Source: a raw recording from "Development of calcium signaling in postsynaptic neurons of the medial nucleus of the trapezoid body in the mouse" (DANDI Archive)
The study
The authors image calcium in MNTB neurons, auditory brainstem cells each driven by a giant glutamatergic synapse (calyx of Held), in slices from mice aged one day to three weeks. Hearing starts at about day 12. They give receptor agonists or trains of electrical stimuli.

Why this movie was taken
It is one raw recording of many, made to compare receptor-driven calcium signals across ages; it was not picked for what it shows. NMDA, an agonist of NMDA-type glutamate receptors, was applied to a slice from a female, postnatal day 21. Dose and time of application are not stored. Widefield GCaMP fluorescence (brighter when calcium rises). Left: fluorescence, uncorrected for bleaching. Right: dF/F against the first 40 s, roughly bleach-corrected using the last 40 s (black -2.7%, dark grey none, white +8.1%). 100 frames, about 6 s apart, 0 to 595.2 s; every second raw frame, pixels binned 4x4. No scale. Motion is uncorrected: paired light and dark edges suggest movement, slow darkening may be bleaching, and bands or uniform shifts may be optical.

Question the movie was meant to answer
Does calcium in MNTB neurons of this age change during a recording with NMDA application, and if so in which cells, when and how?

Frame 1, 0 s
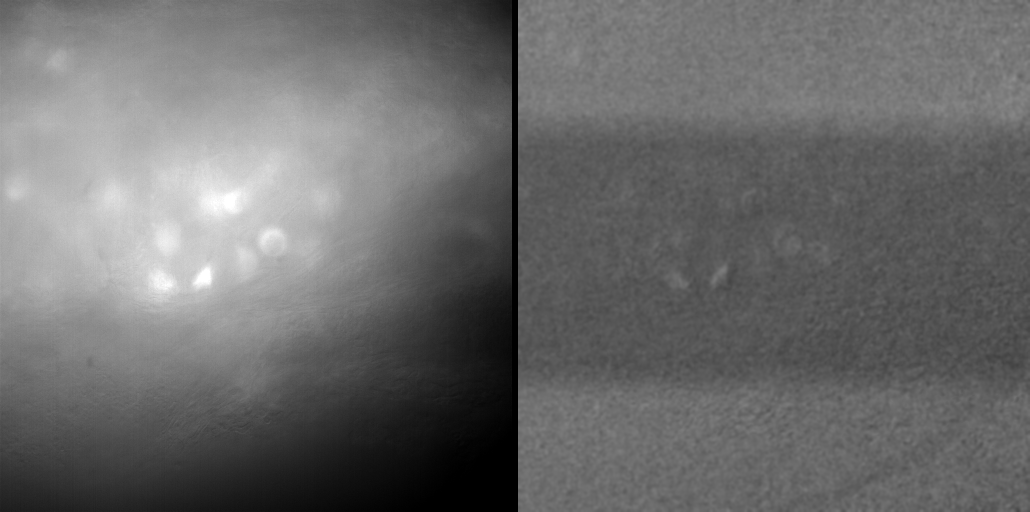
The principal neurons of the MNTB sit at rest here, before any identifiable response to NMDA. Each one is normally driven through a single calyx of Held, which wraps the soma and releases glutamate to relay precisely timed spikes; the neuron in turn sends glycinergic inhibition to other auditory brainstem nuclei. Fast transmission runs through AMPA receptors. NMDA receptors pass calcium, but need a co-agonist and enough depolarization to expel magnesium from the pore. In other work on this synapse, NMDA currents shrink around hearing onset, so at P21, more than a week later, the question is how much receptor-driven calcium entry remains, and whether pumps, buffers and voltage-gated calcium channels shape it.

About ten rounded somata stand out from hazy out-of-focus tissue, probably GCaMP-expressing principal neurons. One has a bright rim around a dimmer centre, as expected when the indicator is kept out of the nucleus. Brightness differs widely between cells, but expression, depth and resting calcium all contribute, so it does not rank their activity. In dF/F, a few somata lie only slightly above baseline, which could be early bleaching or slight movement as easily as calcium; the broad horizontal bands cross cells and neuropil alike and are optical.

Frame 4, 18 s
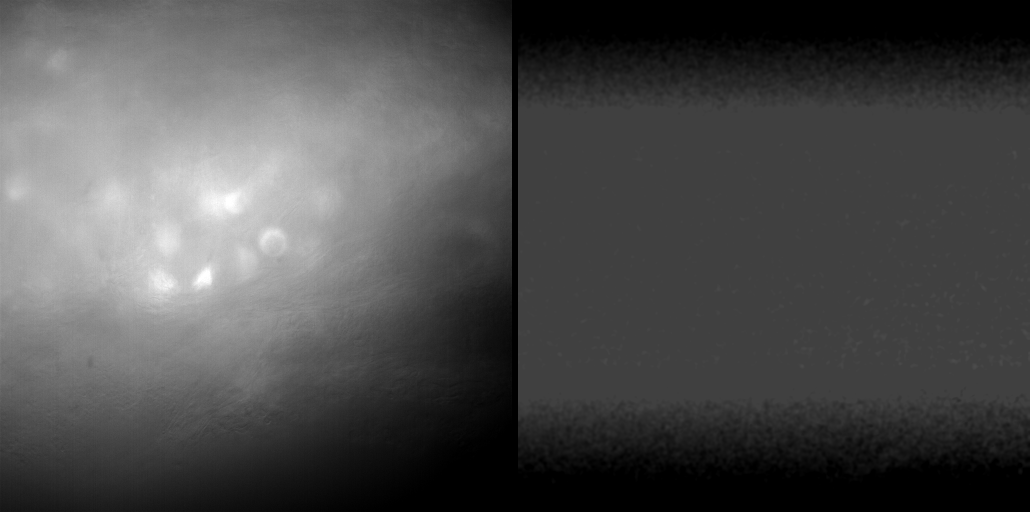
The principal neurons show no identifiable calcium response over these 18 s. The slight excess in a few somata at the start, clearest in two neighbouring bright cells and the ring-shaped one, fades by 6 s and is almost gone by 12 s, while the same cells keep their shape and relative brightness in raw fluorescence. A decline from the first frame suits early bleaching or a light-driven settling of GCaMP, which would show most in the brightest cells. A small resting calcium load being cleared, or slight movement, could look similar. An NMDA response should instead rise in the somata, and none does.

The near-perfect flatness at 18 s is not proof of silent cells: this frame lies inside the baseline window, so values near zero are partly built in. The darkening at the upper and lower margins crosses all tissue in straight bands and is optical. Whether NMDA has reached the slice yet is unknown.

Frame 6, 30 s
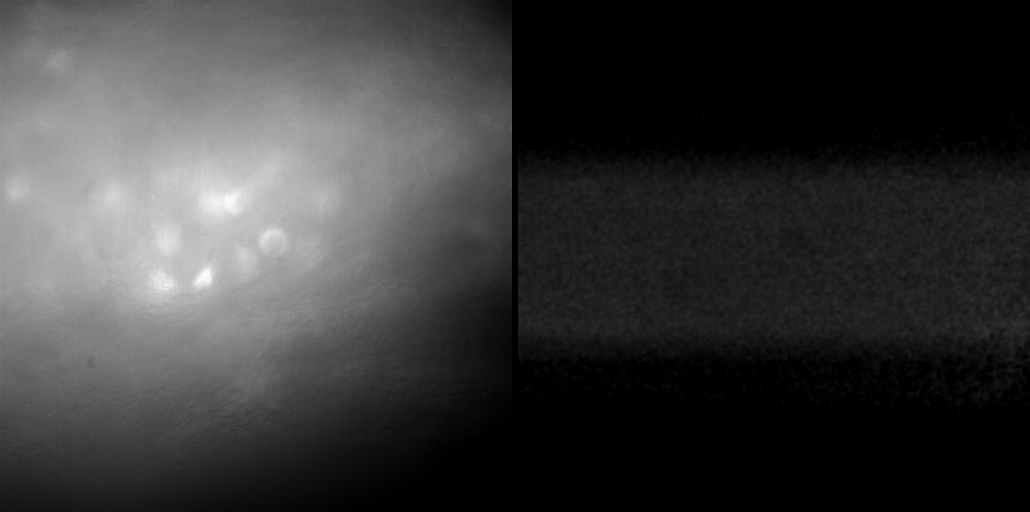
The principal neurons still show no calcium response to NMDA by 30 s. The same somata, including the ring-shaped one, keep their outlines and relative brightness, and none rises out of the surrounding tissue in dF/F. The middle of the slice sits slightly below baseline at 24 and 30 s, but somata and neuropil drop together, with straight-edged bands that shift between frames, so this is illumination rather than calcium being cleared. A faint darker patch near the somata at 24 s is no larger than the noise.

Calcium entry through NMDA receptors should load individual neurons and pick out their somata. Its absence fits agonist that has not yet arrived as well as magnesium-blocked or sparse receptors, and these frames cannot separate them.

The flatness at 18 s is even weaker evidence of quiet cells than I suggested: the flat zone moves to the margins at 24 s, so it probably marks whichever frame sets the baseline there.

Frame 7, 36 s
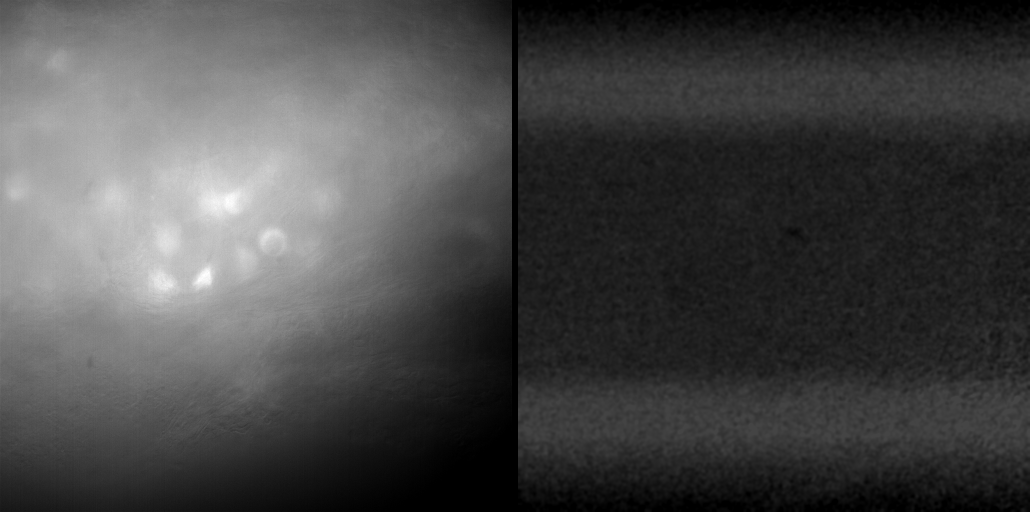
The principal neurons still show no NMDA-driven calcium rise at 36 s. Every soma keeps its outline and relative brightness, and none emerges above the tissue in dF/F; the brighter bands at the upper and lower margins cross all tissue evenly and are optical.

The one local change is a small dip at the upper rim of the ring-shaped neuron, barely visible there at 30 s and clearer now. The faint patch I dismissed as noise at 24 s may have been its start. The dip covers only part of one cell and goes in the wrong direction for calcium entering through NMDA receptors, which should brighten the cytoplasmic rim. A slight drift or focus change at this sharp edge is the likeliest cause, although no matching bright edge is visible. Bleaching or a local fall in calcium is possible, but neither readily explains why only part of the rim dims. Whether it spreads around the rim or gains a bright partner should help decide.

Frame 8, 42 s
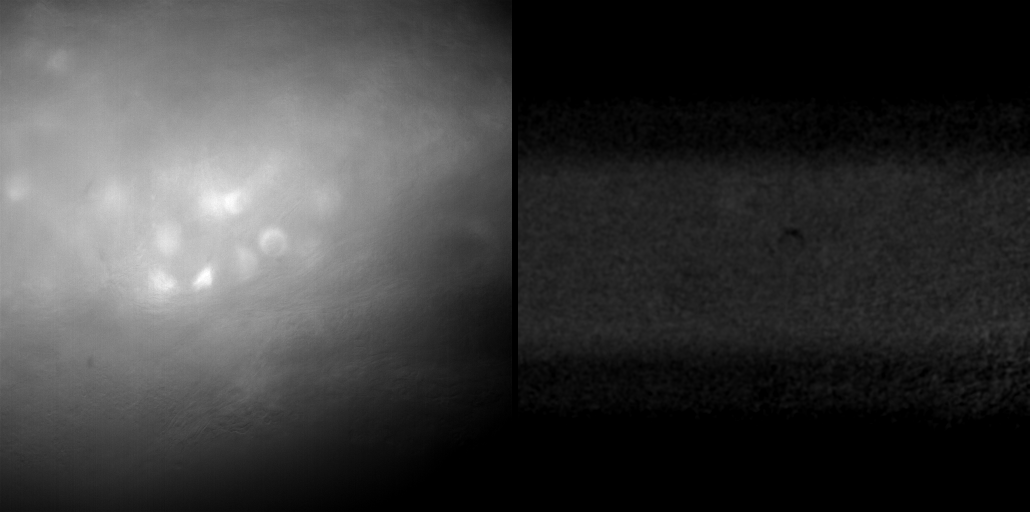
The principal neurons still show no calcium rise at 42 s, and this is the first frame outside the baseline window, so the lack of a somatic response is no longer partly built in. The bright neighbouring somata blend into the tissue in dF/F. The dark margins cross all tissue and are optical.

In the ring-shaped neuron, the dip has lengthened from a spot into a thin arc over the top of the rim and down one shoulder. Its growth over successive frames makes noise unlikely, and its match to the cell's edge ties it to that soma. Still, it has no clear bright partner and does not close the ring, so simple sideways drift is not confirmed. A small tilt or focus change, or the soma's edge pulling in slightly, could dim one side this way. A fall in cytoplasmic calcium should dim the rim more evenly, so I think it less likely. None of these is evidence of NMDA receptor opening.

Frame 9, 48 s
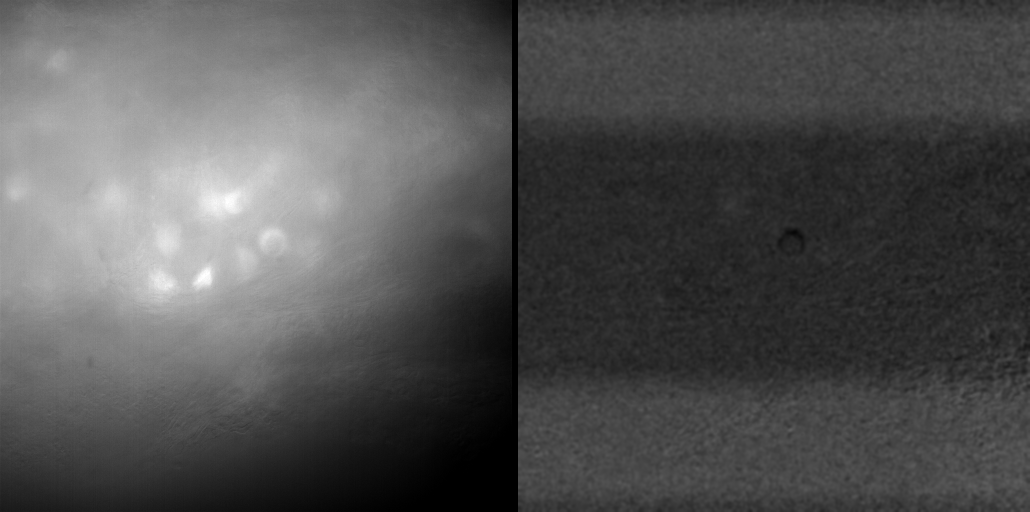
The ring-shaped neuron is now losing fluorescence around almost its whole cytoplasmic rim, while its centre stays near the surrounding level. The arc seen at 42 s has nearly closed, still deepest at the top where it began. This weakens simple sideways drift, which should brighten the opposite edge, and also weakens my earlier objection that a calcium fall would dim the rim more evenly.

A drop in resting calcium, through extrusion or reduced entry, could now fit, as could bleaching or loss of indicator from the cytoplasm. A small focus change remains at least as likely, since this is the sharpest soma, and paired light and dark texture in the fibrous tissue shows the slice shifting slightly.

The other neurons show no convincing NMDA response. One of the two touching somata at the centre of the cluster, which I will call the central soma, has a faint light spot about 0.4% above its surroundings, already hinted at 42 s. It is just clear of noise and too small to separate calcium entry from a cell coming into focus. The margins' jump from dark to bright is optical.

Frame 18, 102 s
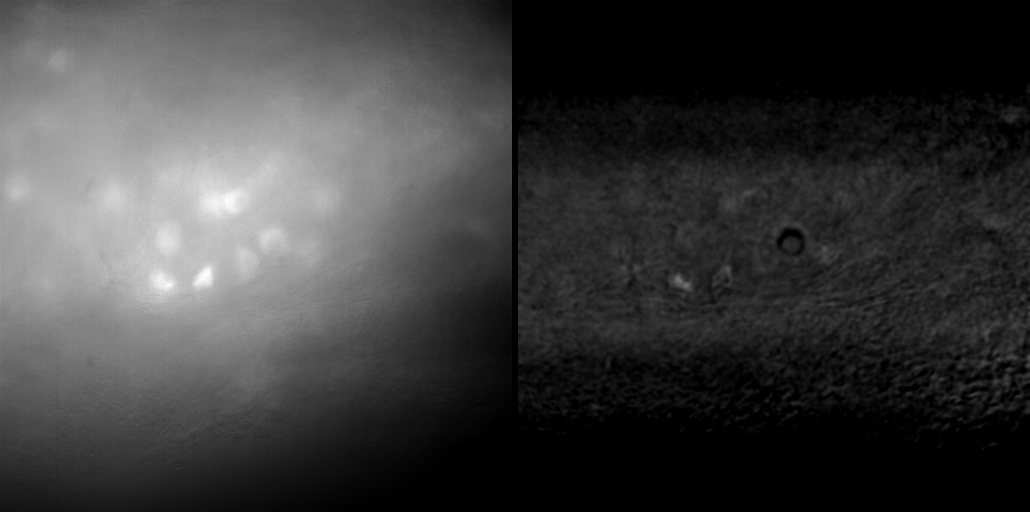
The slice is probably slowly changing depth, and several somata brighten as it does. In the ring-shaped neuron, the rim's loss deepens into a broad, closed ring while the centre holds level with the tissue, and in raw fluorescence the cell looks more like a filled disc. Its outline softens by about a quarter while other somata sharpen slightly, so I now favour defocus over the fall in calcium I raised at 48 s. Indicator entering the nucleus of an unhealthy cell is a less likely alternative.

Of the two brightest lower somata, one develops a compact bright patch from about 60 s and stands about 1.7% above its surroundings at 102 s. It is not alone: the central soma, a wedge-shaped soma beside the ring-shaped neuron and the two outlying upper somata are each up by about 0.6-1.1%. Slow NMDA-driven calcium entry could do this, but so could cells coming into focus, and the rises share no abrupt onset. The lower soma's neighbour brightens mainly along its outline, which suits movement, refocusing or swelling better. Paired-edge texture spreads through the surrounding tissue, so none is a secure NMDA response; the margins' collapse at 102 s is optical.

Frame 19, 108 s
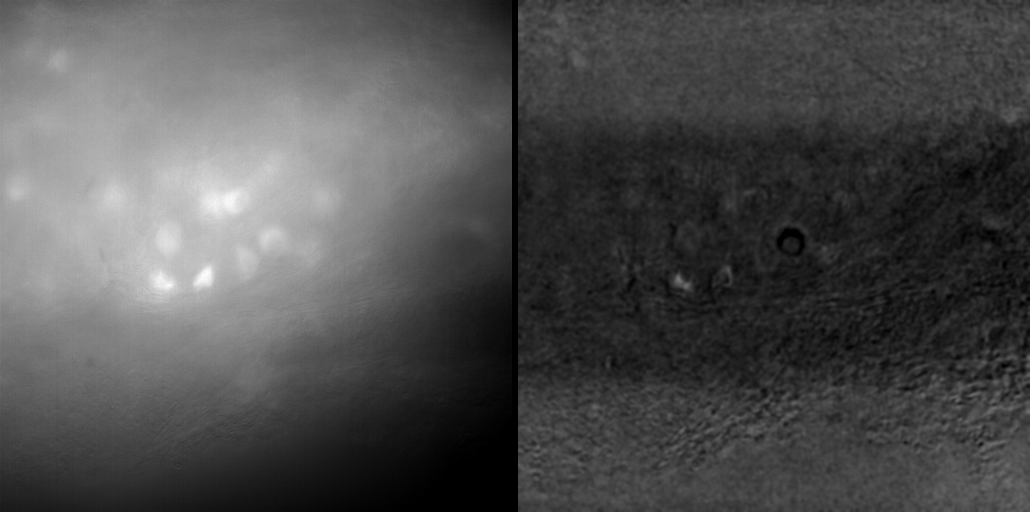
The neurons change little over these 6 s, and no NMDA response spreads through the group. In the ring-shaped neuron, the rim loss holds its width and its centre stays level with the tissue. It survives the swing of the margins from dark to bright, so it belongs to that cell, but its steadiness does not separate defocus from a maintained fall in calcium.

The compact bright patch in the lower soma also persists, with its dark flank, while its neighbour is still lit mainly along its outline. Sustained calcium entry would look this steady, but so would a soma that has shifted and stayed there.

One rounded soma above this pair now looks faintly lighter across its body. Calcium filling the cytoplasm could do that, but the excess is barely above the surrounding texture and needs to grow before it counts as a response. Fine paired edges in the fibrous tissue show that the slice is still displaced from its baseline position.

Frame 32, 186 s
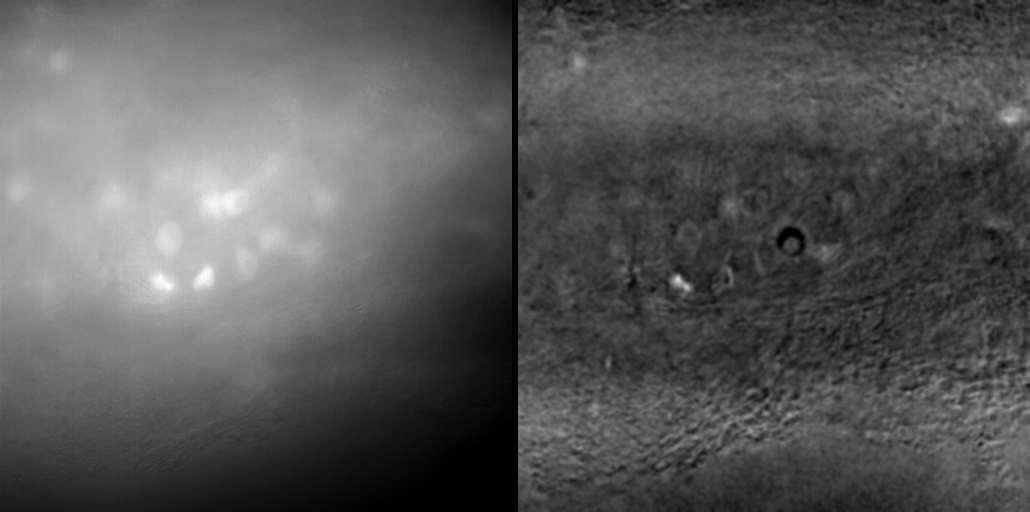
The slow rises steepen together from about 156 s, though without the abrupt jump expected of a strong NMDA response. The outlying upper soma on the right, faintly up since about 100 s, goes from 1.3% above its surroundings to 2.6% by 186 s. The lower soma, the central soma, the wedge-shaped soma and the left outlying soma all climb about twice as fast as before. A common start suggests one cause reaching the group, such as agonist arriving and admitting calcium through the remaining NMDA receptors. The tissue also begins to shift at about the same moment, so movement or a change of focus could equally be that cause.

The soma above the lower pair, which I thought might be filling with calcium at 108 s, now shows mainly a thin light outline, as do several neighbours. That suits shifting, refocusing or swelling better; NMDA-driven ion and water entry could swell neurons, though this is a guess.

The ring-shaped neuron's loss deepens over its top and sides but thins below, and the soma looks dimmer and softer in raw fluorescence, while the brightening somata grow sharper. That exchange favours a depth change, although indicator loss or falling calcium may contribute.

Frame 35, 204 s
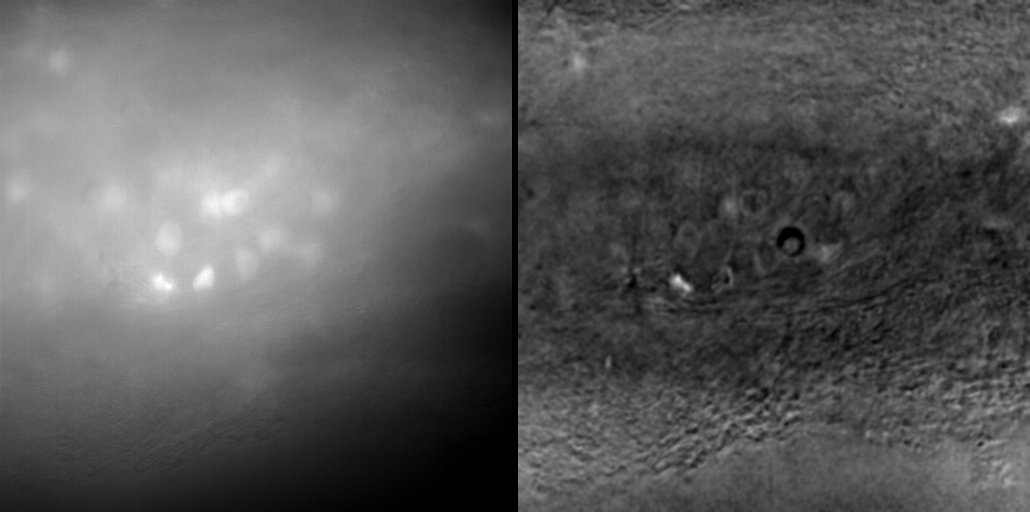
The brightening neurons keep climbing slowly over these 18 s, with no new soma joining and none recovering. Relative to its surroundings, the lower soma gains about 1.4% per minute and the central soma about 1% per minute, with slower gains in the two outlying upper somata. If this is calcium, entry through NMDA receptors, or through voltage-gated channels opened by depolarization, still slightly exceeds removal by pumps and exchangers. Cells still moving into focus would climb just as smoothly, and several neighbours show only outlines.

The wedge-shaped soma beside the ring-shaped neuron brightens at a similar pace. Its uneven shape and its position next to the dark rim make it a weak candidate for calcium entry.

The ring-shaped neuron keeps its uneven loss, broad above and thin below, with no recovery. That suits a lasting change of depth, displacement or indicator loss better than a brief calcium dip. The lower margin's brightening is optical.

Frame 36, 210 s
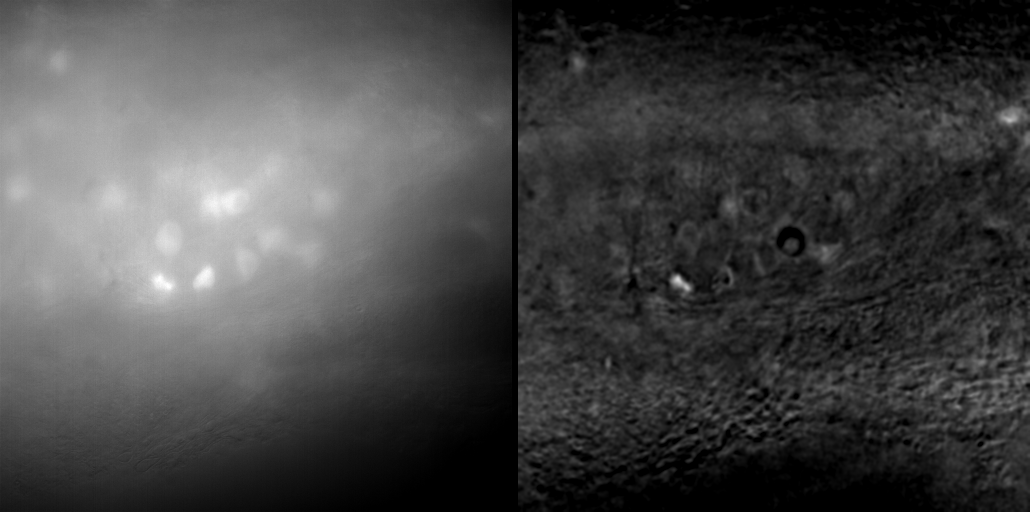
The neurons show no new NMDA response in these 6 s, an interval too short to resolve the slow climb under way. The lower soma's compact patch, the two outlying upper spots and the weak wedge beside the ring-shaped neuron keep their shape and their contrast with nearby tissue. The middle and margins darken together across cells and neuropil, which is optical and not a shared calcium fall. The local signals outlast that swing, so they belong to those places, but slow calcium entry and a slow change of position or focus still look alike.

In the ring-shaped neuron, the spared centre sits low in the soma, making the loss a thick crescent above and a thin strip below. MNTB principal neurons often have off-centre nuclei, so the loss may simply follow where cytoplasm is thickest. The unevenness therefore does not by itself show tilt: falling calcium or indicator loss could produce it too, although defocus remains the better fit to the softened outline.

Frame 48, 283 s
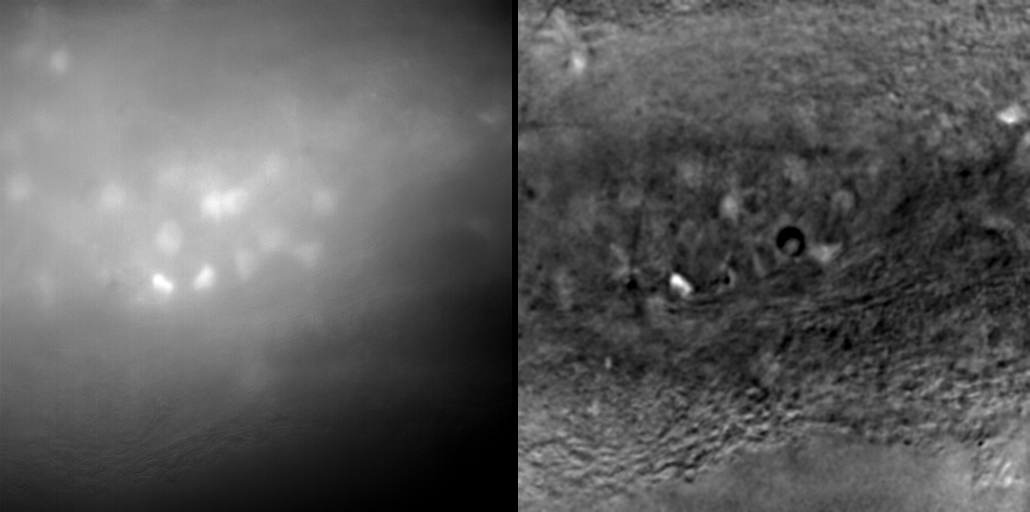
The slow climb continues in the same cells and now includes hazier ones. Between 210 and 283 s the lower soma rises from about 3.9 to 5.5% above its surroundings, its two lobes merging into a nearly filled body; the outlying upper soma on the right reaches 4.4%, the wedge-shaped soma 3.6% and the central soma 3.2%. Calcium entry through NMDA receptors or depolarization-opened channels, outpacing pumps and exchangers, could do this. There is no wave or abrupt shared onset.

Faint, soft patches also emerge over hazy somata above the ring-shaped neuron, at the far left and below the cluster. These cells become better defined as they brighten, as out-of-focus somata would if the slice moved toward their plane, so they do not favour calcium; uneven bleaching is also possible.

Beside the upper-left soma, thin light branches appear once the dark margin lifts, so their start is unknown. They may be dendrites, glia or a displaced structure.

The ring-shaped neuron keeps its dark crescent, and its raw outline almost merges with the haze. Losing the sharpest soma while hazier ones gain definition suits a change of depth better than a transient calcium fall.

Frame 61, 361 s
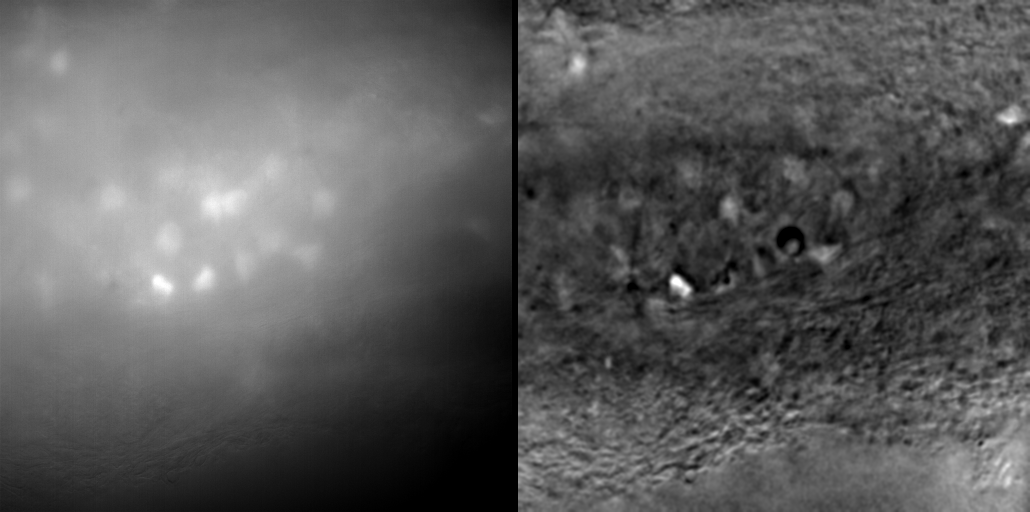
The tissue jolts sideways between about 337 and 355 s, and much of what changes here follows from that movement. The cells shift by about 4% of a soma's width within four frames, after drifting briefly the other way. As they do, a dark upper flank appears on the lower soma, its neighbour's lower crescent lights up while the opposite side darkens, and a dark patch gathers above the wedge beside the ring-shaped neuron. Opposite edges changing together, on the same side in several cells, mark shared displacement; the neighbour's apparent gain disappears when that cell is followed as it moves.

The underlying climb mostly levels off. Allowing for the shift, the two outlying upper somata, the central soma and the wedge are nearly steady after about 310 s, while the lower soma still creeps up, from 5.5 to about 6.4% above its surroundings. If these signals are calcium, NMDA-driven or depolarization-driven entry is now nearly matched by extrusion.

The ring-shaped neuron's crescent stays deep above and thin below, without recovery. Its orientation fits the shared shift, so displacement regains some weight against the off-centre nucleus I raised at 210 s. The general darkening at 361 s crosses cells and neuropil and is optical.

